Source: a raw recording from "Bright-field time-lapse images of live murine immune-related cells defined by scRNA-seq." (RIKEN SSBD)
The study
Single live mouse cells were filmed, then isolated by an automated cell picker and profiled by single-cell RNA sequencing, which assigned each cell's type. One set covers three cell lines (T cell, leukemia, hematopoietic progenitor); another covers primary blood CD4+ T, CD8+ T and B cells.

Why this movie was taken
It is one of many recordings made to pair label-free images of a cell with its sequencing-defined type. This cell was typed as the T cell line; the three lines were apparently imaged as a mixture (inferred from the file name). Greyscale bright field, Nikon Ti2-E, 20x objective, one focal plane; there is no reporter, and brightness depends on optical contrast and focus. 30 frames, 1 min apart, 0 to 29 min. The crop is 32 x 32 µm, enlarged 4x (bicubic) to 0.08 µm per pixel, so true sampling is 0.32 µm. Contrast is fixed; no frames were dropped or averaged. The crop appears re-centred on the cell in each frame, so travel cannot be read. No treatment or control is recorded; medium, temperature and substrate are unknown.

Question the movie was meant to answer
None is stated for this cell; what can be seen of its outline, size and internal texture over 29 min, and do they change?

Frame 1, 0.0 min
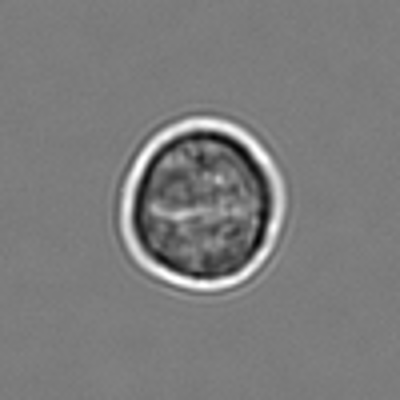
This is a single mouse T-line cell, a lymphoid cell growing without tissue around it. In lymphoid lines generally, a large nucleus fills much of the cell, leaving a thin layer of cytoplasm with mitochondria, vesicles and ribosomes. Beneath the plasma membrane, a cortex of actin and myosin sets the shape: even tension rounds the cell, while local weakening or actin assembly produces blebs or protrusions. No stimulus is recorded, so the movie follows unprompted behaviour over half an hour, asking how steady the outline, size and interior are in a cell typed by its RNA.

The cell now looks intact and rounded, about 11 to 13 µm across depending on where the refractive rim is taken as the edge. Its outline is smooth but slightly angular, with no bleb, uropod or lamellipodium, so it is not visibly polarised for crawling. The interior is finely mottled, as expected from overlapping organelles and chromatin, with a few small bright granules. A bright, slightly curved band about 4 to 5 µm long lies near the equator. It could be a nuclear fold or the boundary between nucleus and cytoplasm; a metaphase plate is possible too, since no nuclear outline is clear. One focal plane cannot decide, but later separation into two masses would favour mitosis.

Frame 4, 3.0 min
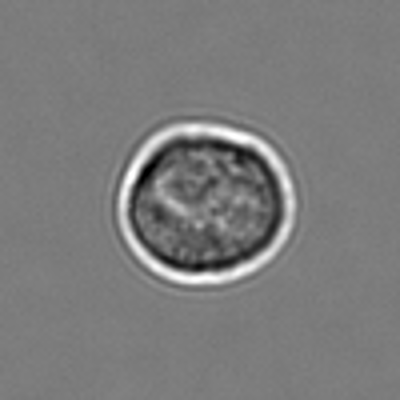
The cell is reshaping its surface minute by minute without getting visibly larger, so its cortex is active rather than holding a steady round shape. A flat facet with a sharp corner forms on one flank by 1 min. By 2 min that flank has filled out and an adjacent stretch has flattened; by 3 min the long axis has changed direction, with the projected area almost the same. Probably, actomyosin tension varies around the cortex, so cytoplasm pushes out where it is weak, as in shallow, broad blebs. No protrusion persists, so this is not a settled front or rear. Rolling of the cell could contribute, because travel and tilt are hidden.

The interior rearranges too: the equatorial band is interrupted by 1 min and by 3 min is a shorter, oblique streak on one side. It has not separated into two masses, and this restless outline is less typical of a stiff, rounded metaphase cell, so a nuclear fold or boundary now seems likelier, though focus could alter its appearance.

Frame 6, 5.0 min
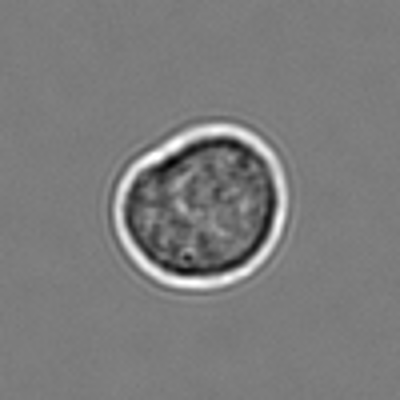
The cell keeps deforming on the same flank, and its cortex now produces a point and then an inward curve within two minutes. At 4 min that flank rises into a blunt peak with nearly straight shoulders. By 5 min the peak is gone, leaving a broad dome beside a shallow concavity, while the opposite side stays smoothly rounded and overall size barely changes. Even tension around a pressurised cell would not give a concave stretch, so the cortex there is probably contracting locally, or is held back between two bulging regions. The dent is one-sided, so it gives no good evidence of a cleavage furrow; rolling could still contribute.

Inside, the streak bends at 4 min into an arc around a rounded region beneath the peak, then breaks into two short pieces by 5 min. That curvature fits a nuclear edge or fold better than a metaphase plate. A small dark granule with a bright rim, perhaps a vesicle or lipid droplet, comes into view near the opposite cortex at 5 min, possibly just by entering focus.

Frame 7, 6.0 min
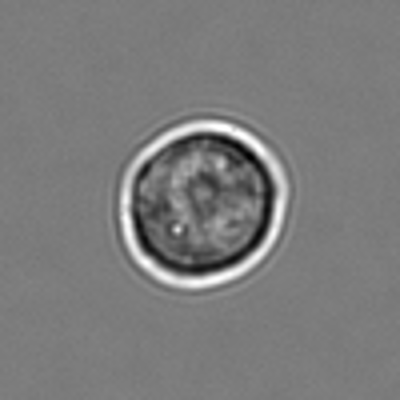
The cell has relaxed back toward a sphere: within one minute the inward curve is gone and its flank bulges outward, leaving only a slight flattening. A cleavage furrow would normally deepen, so its loss weakens that reading further. Probably, the local contraction eased and internal pressure pushed the membrane back out, with cortical tension evening the curvature. The outline is now nearly equal in width and height, with one shallow corner on a neighbouring flank and little change in projected area.

The interior has changed more than the outline. The streak fragments are no longer distinct, and a dark, irregular loop about 2 to 3 µm across lies near the centre, perhaps a nuclear fold or a nucleolus. A bright granule sits about 2 µm inward from where the dark one was. If it is the same vesicle or droplet, the reversed contrast suggests that it changed depth, so rolling, internal flow or a focus shift could explain much of this rearrangement.

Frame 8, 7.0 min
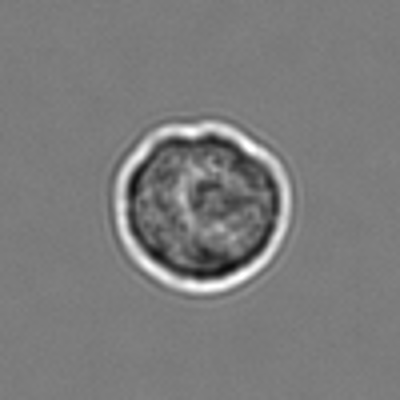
The cell has gone from nearly round to scalloped within a minute, so the relaxation at 6 min was brief. Two shallow notches and a gentler inward curve, roughly 4 to 5 µm apart, now separate low, broad bulges along one side, while the opposite side stays smoothly convex. Several dents at once suggest that the cortex is divided into patches: probably, actomyosin pulls in at the dents while internal pressure pushes the weaker stretches between them outward, as in shallow blebbing. Actin-driven ruffling could look similar. A cleavage furrow would be expected to pinch from opposing sides, and none does. Despite the dents, projected area rises by about 5%, which fits a slightly flatter body, or a tilt, better than a minute of growth.

The dark central loop persists as a broken arc, and the pale zone beside it has sharpened into a curved band about 5 µm long. Their retained arrangement argues against a large roll and fits a nuclear fold or edge shifting through focus. The bright granule is no longer visible, probably having moved out of the focal plane.

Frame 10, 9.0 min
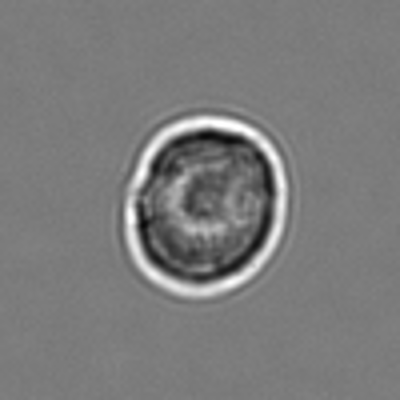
The cell erases one set of dents and makes a new one elsewhere, so the contractile patches in its cortex are probably short-lived rather than fixed. By 8 min the scalloped side has smoothed into a long flat facet ending in a blunt corner. By 9 min that side has domed outward, while a shallow notch appears on a neighbouring flank. The cell narrows from about 13 to 12 µm and lengthens by about 1 µm the other way, with nearly the same projected area. Contents are probably being pushed toward the relaxed stretch, though rolling could contribute.

Inside, the pale zone first breaks into patches around a small dark ring, then forms a horseshoe about 5 µm across around a darker core. A folded or indented nucleus fits, but a chromosome plate turned face-on could also look ring-like, so mitosis remains open. Fine fringes beneath the cortex suggest a change in height or focus, which may explain part of this. A dark granule beside the cortex at 8 min is no longer distinct.

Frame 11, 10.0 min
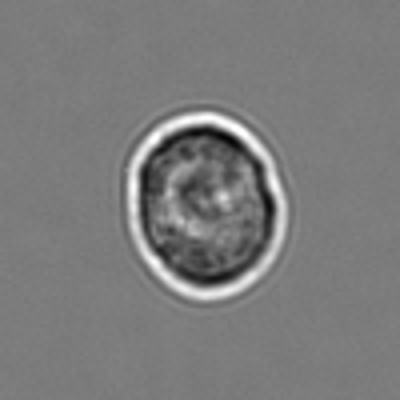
The cell has relaxed one dent and formed another on the opposite flank, so its cortex is still shifting the place where it draws inward. The notch seen at 9 min has smoothed into a nearly straight side, while a shallow concavity above a low bulge now marks the other side. The cell is slightly longer, by about 0.5 µm, and its width is almost unchanged. Probably, actomyosin tension fell in one patch and rose in another. Both dents lie near mid-length, where a cleavage furrow could form, but the first reversed instead of deepening and no two masses have separated, so division is not supported.

The pale crescent and darker core keep their place as the dent changes sides, which argues against a half-turn having carried the same notch across and fits a folded nucleus. A bright granule about 1 µm wide, perhaps a vesicle or droplet, is now distinct beside the core. The cortical fringes have given way to coarser mottling, so a focus change may have revealed it.

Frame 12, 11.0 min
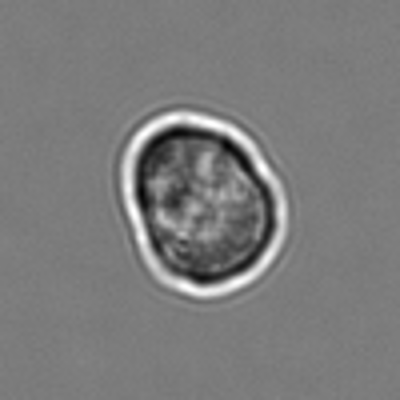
The cell keeps one contracted patch for a second minute while it flattens the opposite flank, so cortical tension is now skewing the whole body. The dent has broadened beside a straightened shoulder and now sits near mid-length once the new tilt of about 13° is allowed for; the bulge next to it persists. Overall length and width change by less than about 0.5 µm. Probably, cytoplasm shifts between the slacker regions as the two sides tighten. Opposing flanks drawn in together could be an early furrow, but both are very shallow, at 0.2 µm or less, so brief cortical contraction remains likelier. Slight turning of the cell could account for the tilt.

The pale crescent has broken into patches, and the dark core lies about 1 µm nearer the flattened flank. A pale, elongated patch appears near one end, the bright granule is no longer distinct, and a dark granule, perhaps a vesicle or droplet, lies beneath the flattened flank. This weakens the case for one stable nuclear fold, although fine fringes near the cortex suggest that focus or height changed too. No second chromatin mass is evident.

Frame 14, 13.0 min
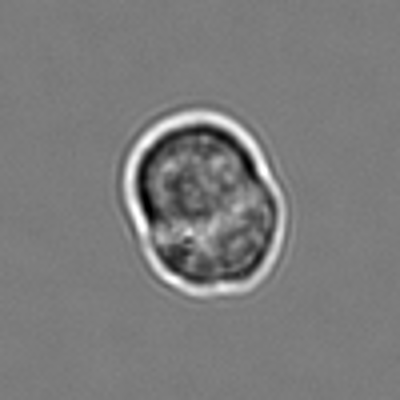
The cell is now at its most elongated and has become two-part: one end keeps a thick, dark refractive edge, while the other has a thinner, fainter edge and coarser contents. At 12 min it had stretched into a tilted oval of about 13 by 10 µm, and the dent present since 10 min remained on one flank as a slight concavity. By 13 min that dent has deepened again and a second lies on the opposite flank about 10 µm away, with a pale band between them and a small notch at the far end of the fainter part. The long axis, the first dent and the interior pattern all turn the same way by roughly 20°, so the cell has probably turned in the plane, carrying the dent with it. Probably, a cortical contraction lasting several minutes has tightened into a waist, pushing cytoplasm into a weaker region, which may be flatter or at a different height. Broad blebbing or the start of polarisation could do this.

The larger part holds a dark, rounded zone about 4 to 5 µm across, perhaps part of the nucleus, and the smaller part a dark granule and irregular patches, perhaps organelles. The paired indentations make an early cleavage furrow more plausible than at 11 min, but the parts look unequal and no second chromatin mass is clear. Deepening would favour division; relaxation would favour cortical contraction.

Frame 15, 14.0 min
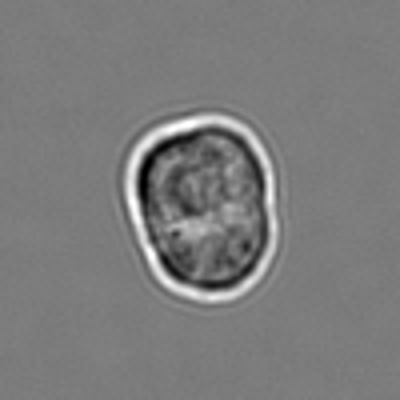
The cell lets go of one side of its waist and keeps the other, so the paired indentations at 13 min were more probably uneven cortical contraction than a cleavage furrow. One flank is now nearly straight, while the other keeps a dent about 0.15 µm deep, much as it was a minute ago and in its fifth minute. This contracted patch is therefore longer-lived than the earlier dents. The notch at the far end has filled into a smooth dome, while the opposite end has flattened obliquely. The cell is no wider than before, so it has not begun to round up. Its long axis, the persistent dent, the interior pattern and a dark granule all turn the same way, mostly by about 12 to 15°, so the cell has probably turned again in the plane. The fainter part has regained a dark edge, so its weak rim was probably a passing difference in height or focus.

The contents stay two-part: a dark arc encloses a rounded zone 4 to 5 µm across in the larger part, and a pale band separates it from mottled cytoplasm holding two small dark granules, perhaps vesicles or droplets. This suggests an off-centre nucleus with organelles gathered to one side. The dark zone alone would be small for a whole lymphoid nucleus, which in B cells can fill up to 80% of the cell volume [PMC12785203], so it may be the core of a nucleus reaching to the paler border, or a large nucleolus. No second chromatin mass is evident.

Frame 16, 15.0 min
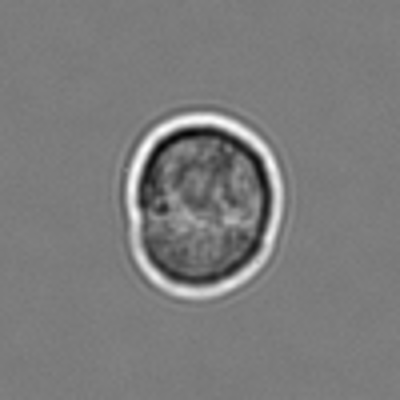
The cell has rounded up further while its cortex shifts its inward pull to the other flank, which weakens the case for division again. The dent seen at 14 min has bulged out into a smooth convex side, and the obliquely flattened end has become a dome. The formerly straight flank now has a small, shallow notch near mid-length. The cell is about 0.5 µm shorter and slightly wider, so its contents were probably redistributed as tension evened out over most of the surface, with one small patch still contracted or held back. A maturing cleavage furrow should not lose one side.

Inside, the rounded zone and pale band keep their order, supporting an off-centre nucleus, but the dark arc is fainter and the band patchier, perhaps from a small change in depth. A dark granule about 1 µm wide now lies just inside the notch. If it is the one previously near that flank, it moved about 2 µm toward the nuclear end, perhaps with cytoplasmic flow or a slight roll; another vesicle entering focus is equally possible.

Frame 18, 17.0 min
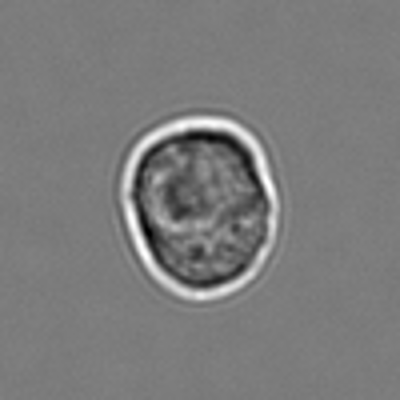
The cell releases its small notch by 16 min and tightens elsewhere, continuing its cycle of short-lived cortical contractions. Its flank then forms a blunt corner beside a straight facet. By 17 min that corner has rounded, and the opposite flank is drawn into a shallow concavity ending in a mid-length shoulder. Below the shoulder the rim is thinner and fainter, as at 13 min. The cell ends up broad around the presumed nucleus and tapered at the organelle-rich end, with overall size nearly unchanged. Probably, tension on both flanks squeezes cytoplasm toward a weaker stretch; no protrusion shows a committed front.

The dark arc and the pale band around the rounded zone sharpen again, supporting an off-centre nucleus over a chromosome plate. If the granule beside the notch is the same throughout, it travels about 2 µm per minute away from the nucleus and along the cytoplasmic end, where a second now appears. The rounded zone shifts slightly in the same rotational sense, so internal flow or slight turning of the cell could explain both.

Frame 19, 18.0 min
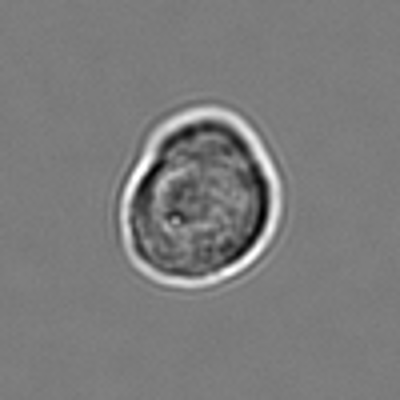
The cell has reversed its taper within a minute: the end near the presumed nucleus is now a narrower dome and the organelle-rich end has broadened, so its cortex still sets no lasting front or rear. The concavity at 17 min has bulged out, while a shallow notch on the opposite flank and a straightened side now bound a dome about 9 µm across at its base. Overall size hardly changes. Probably, actomyosin tightened around the dome's base and internal pressure filled a slacker cap, as in a broad bleb; slight rolling could contribute. The notch is one-sided and off-centre, so it does not resemble a cleavage furrow.

Mottled material now lies between the dome and the pale arc around the rounded zone, so the nucleus, if that is what it is, looks less off-centre than before. A bright, dark-rimmed granule about 1 µm wide appears at the zone's edge, perhaps a vesicle or droplet entering focus.

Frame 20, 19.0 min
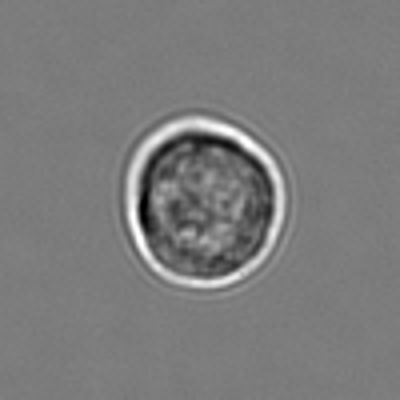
The cell pulls its dome back in and rounds up within a minute, so the bulge at 18 min was another passing shape and not the start of a lasting protrusion. The notch at the dome's base has swollen into a smooth convex flank, while the opposite shoulder is now a nearly straight facet with a very slight dip. The cell is about 0.7 µm shorter and slightly narrower, so its projected area falls by several percent. Probably, cortical tension evened out and drew the contents into a more spherical, taller body; tilting could also shrink the outline, so this need not mean lost volume.

The pale arc and rounded zone have broken into coarse mottling, leaving the nuclear edge unclear. The sharp granule is replaced by a broader bright patch under a dark arc, about 1.5 µm away. It may be the same vesicle or droplet, moved and defocused as the cell changed height. No second chromatin mass is evident.

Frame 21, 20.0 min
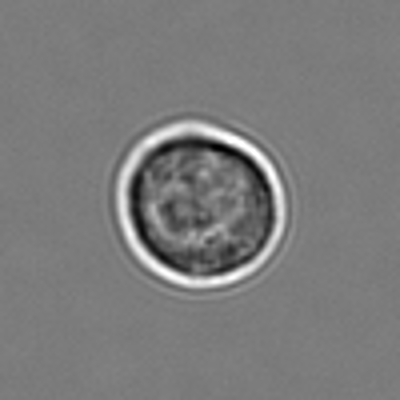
The cell widens by about 0.8 µm and shortens by about 0.5 µm, becoming nearly equal in both directions, so its cortex is still redistributing the contents. The slight dip in the straight facet has filled out and the opposite flank bulges sideways, while the dome between them has flattened into a blunt corner with two straighter shoulders. Probably, tension rose across that end as the flanks slackened, and internal pressure pushed cytoplasm outward; slight rolling could add to this. Projected area recovers by only a few percent, which suits a change in height or tilt better than a change in volume. No furrow is present.

The pale arc is back as a broad horseshoe about 7 µm across, enclosing a darker rounded zone and separating it from coarse, granular material beneath the nearby cortex. Its return within a minute suggests that the boundary only left focus at 19 min, and supports a large nucleus with organelles crowded to one side. The bright patch is no longer distinct, probably because it changed depth.

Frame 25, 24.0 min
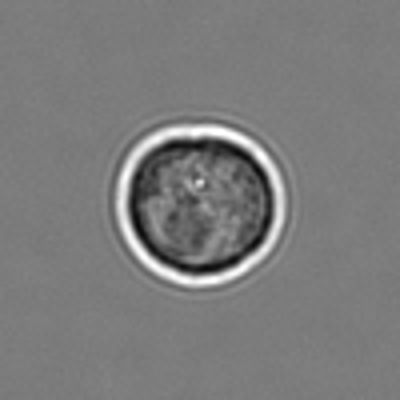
The cell keeps shifting its cortical contractions but ends rounder, and its contents are rearranged. The blunt corner flattens into an oblique facet by 21 min, which becomes slightly concave at 22 min as a lower flank straightens. By 24 min only slight dents remain, with overall size nearly unchanged. Probably, tension evened out again; no furrow forms.

A bright granule, probably a vesicle or droplet, appears near the nuclear edge at 21 min. If it is the same one throughout, it skirts the dark zone and ends about 4 µm away, covering 1 to 2 µm each minute. It blurs at 22 min and sharpens by 24 min, as if changing depth. Meanwhile the presumed nucleus shifts roughly 2 µm the opposite way, toward the cortex where granular material had gathered. Slow rolling could move structures at different heights in opposite directions; a nucleus displacing cytoplasm around itself, or motor transport of the granule, is also possible. The nuclear position is therefore less fixed than earlier notes suggested.

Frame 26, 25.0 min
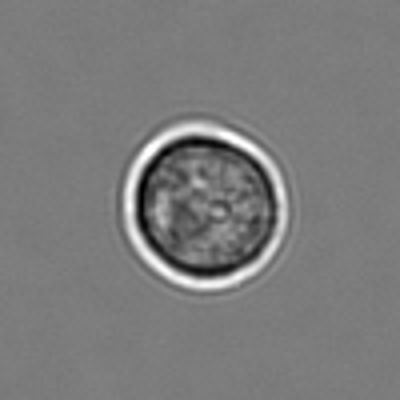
The cell evens out its cortical tension further, becoming almost circular: the small dents left at 24 min have filled, and only one shallow, oblique facet remains on a neighbouring flank. It narrows by about 0.3 µm and lengthens by a similar amount. Its projected area is now the smallest so far, roughly 10% below that of its elongated phase from 8 to 15 min. A body that rounds up and stands taller would shrink in outline like this without losing volume, though tilt or a focus change could contribute. No paired constriction or second chromatin mass appears, so division remains unsupported.

The interior changes more than the surface. The sharp granule fades to a broader pale patch in nearly the same place, while a bright spot with a dark ring, almost 2 µm across, appears nearly 3 µm away beside the dark zone. Because the patch remains, the ringed body is more likely a second vesicle or droplet entering focus than the first one moving, though that is not excluded. The pale boundary of the presumed nucleus also shrinks to a short band near one flank, leaving its far edge unclear. Slight rolling or a change in height could explain both.

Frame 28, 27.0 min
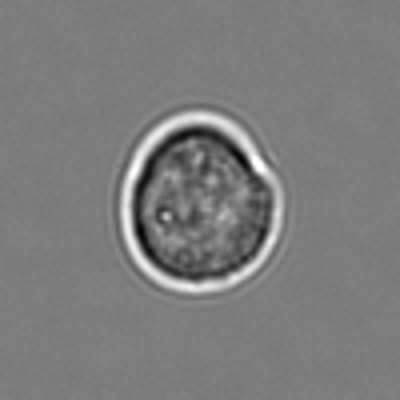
The cell abruptly ends its near-round phase as its cortex draws in around a bulge. By 26 min a blunt peak about 7 µm across rises between a sharp notch and a shallower dip, and projected area grows by about 6%. By 27 min the dip has filled and the peak has become a dome about 11 µm wide at its base, while the longest dimension rises by only about 0.3 µm. Probably, tension beside the bulge squeezes cytoplasm into a slacker cap, as in a broad bleb. The notch now lies about 3 µm farther round the outline, but the dome's tip, the granule and the interior pattern also turn the same way, by about 20 to 40°. The cell has therefore probably turned in the plane, carrying one persistent notch with it; a travelling constriction is not needed for this step. The notch is one-sided, so division remains unsupported.

If the ringed granule is the same one, it moves 2 to 3 µm each minute toward the opposite flank. At 26 min it overlaps the dark zone, so it probably passes above or below the presumed nucleus, and the turn accounts for part of its next step. The dark zone's pale border is lost in mottling by 27 min, so a height change may contribute.

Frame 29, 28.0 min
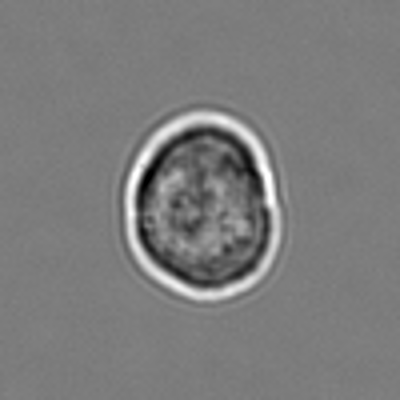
The cell moves its constriction relative to its body for the first time since the notch formed: the notch lies about 3 µm farther down the same flank and is shallower, near mid-length, while the long axis has hardly turned. The in-plane turn that could explain the previous step is not evident here, so a shift of cortical tension, or an old dent easing as a new one forms, is likelier, though a roll out of the plane could look similar. Travelling regions of high curvature that depend on myosin II are known in unattached Dictyostelium, but they move at about 35 µm per minute [PMC3305346], roughly the whole outline of this cell between frames, so a wave that fast could not be followed here. The domed cap has grown to about half the cell, probably because cytoplasm passes into the slack region. The cell is about 0.6 µm narrower and longer, so it is being squeezed with no clear change in volume. The notch has moved and weakened without a matching one opposite, which again argues against a cleavage furrow.

The ringed granule is no longer distinct where it was. A fainter ringed spot lies about 1.5 µm closer to the opposite cortex, possibly the same vesicle or droplet continuing its drift and losing focus. Dark patches form a broken central ring, but no nuclear edge is clear.

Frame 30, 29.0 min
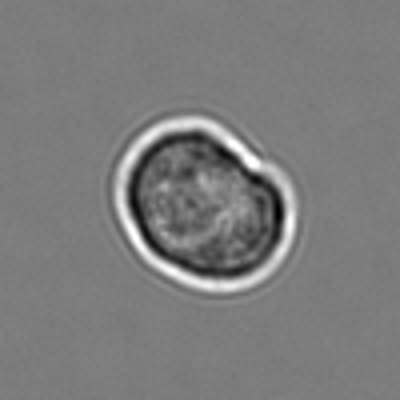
The cell tightens its constriction again, making the deepest notch yet, about 0.4 to 0.5 µm, as its long axis swings by about 45°. The notch lies about 3 µm back along the flank from its last position, but it has turned with the long axis, by nearly 40°. With that swing undone it lies close to its place at 28 min, so the cell has probably turned in the plane and carried it back. A facet on the opposite flank does not turn with them, so the cortex must also have reshaped. Measured along the turned axis, the notch is near mid-length, slightly toward the far end.

The opposite flank is almost straight, with no matching indentation, so this is a one-sided cortical contraction and gives no good evidence of a cleavage furrow; no second chromatin mass is clear either. A pale arc again borders a rounded zone in the larger part, probably the nuclear edge returning to focus, with granular cytoplasm beyond it.

Over 29 min, the cell changed outline and internal texture repeatedly without clear growth, lasting polarity or completed division.

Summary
This T-line cell behaves as a pressurised body under a restless cortex. Probably, patches of actomyosin tension pull the surface in while internal pressure pushes slacker stretches out; neither actin nor myosin was labelled. Most patches last about a minute, but one dent lasted five. The nearly round cell at 0 min formed a peak and dent at 4–5 min, relaxed at 6 min and became scalloped at 7 min. From about 9 to 18 min it was mostly elongated, reaching about 13 by 10 µm at 12–14 min. One flank stayed dented from 10 to 14 min, and a brief second dent made a waist at 13 min. It rounded up at 19–25 min, passing through low corners and facets, then bulged beside a notch at 26 min and lengthened again to 29 min, when that notch was deepest. The cell also seems to turn in the plane by 15–45° at times (12–15, 26–27 and 28–29 min), carrying dents and contents with it. Inside, a pale arc bordering a rounded zone, probably the nuclear edge, repeatedly faded and returned (9, 20 and 29 min), while granules shifted. No separation into two cells was seen.

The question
The movie partly answers it. The outline clearly changes: nearly round at 0 min, elongated and dented at 10–14 min, almost circular at 23–25 min, and notched and elongated at 29 min. Single dents are shallow, at most about 0.5 µm. Size stays near 11–13 µm across, but projected area varies by about 10%: it peaks at 8 min, stays high while the cell is elongated, is lowest at 25 min and recovers by 29 min. This could reflect height or tilt, so neither growth nor constant volume is shown. The interior also changes, from a streak at 0 min to a horseshoe at 9 and 20 min and an arc at 29 min, but one focal plane cannot separate organelle movement from rolling or refocusing. Two other T-line recordings from the set also reshape continually, but elongate less; one leukemia-line cell keeps a round body with small projections. So few cells cannot show whether these features distinguish T-line cells.

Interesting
First, the notch shifted about 3 µm per minute at 26–28 min, then lay about 3 µm back at 29 min. The first and last shifts are mostly explained by the cell turning; only the step at 27–28 min looks like tension moving along the body, with low confidence. In unattached Dictyostelium, myosin-dependent curvature waves travel about ten times faster [PMC3305346], too fast to follow at one frame per minute. Faster three-dimensional imaging of labelled myosin and membrane, with and without myosin inhibition, would test this.

Second, the dent at 10–14 min outlasted all others and accompanied the most elongated shapes. Only one side of the waist at 13 min persisted a minute later, and the notch at 29 min has no partner opposite, so I am fairly confident that neither was a maturing furrow, although the movie ends with the second still present. A DNA label and longer filming would separate cortical contraction from division.

Third, the recurring arc suggests a large, sometimes off-centre nucleus with organelles gathered beside it, and its displacement at 20–24 min could mean the nucleus moves as the cortex deforms. Confidence is moderate for the nuclear edge and low for movement. Nuclear and membrane labels in z-stacks would distinguish nuclear movement from whole-cell rolling.

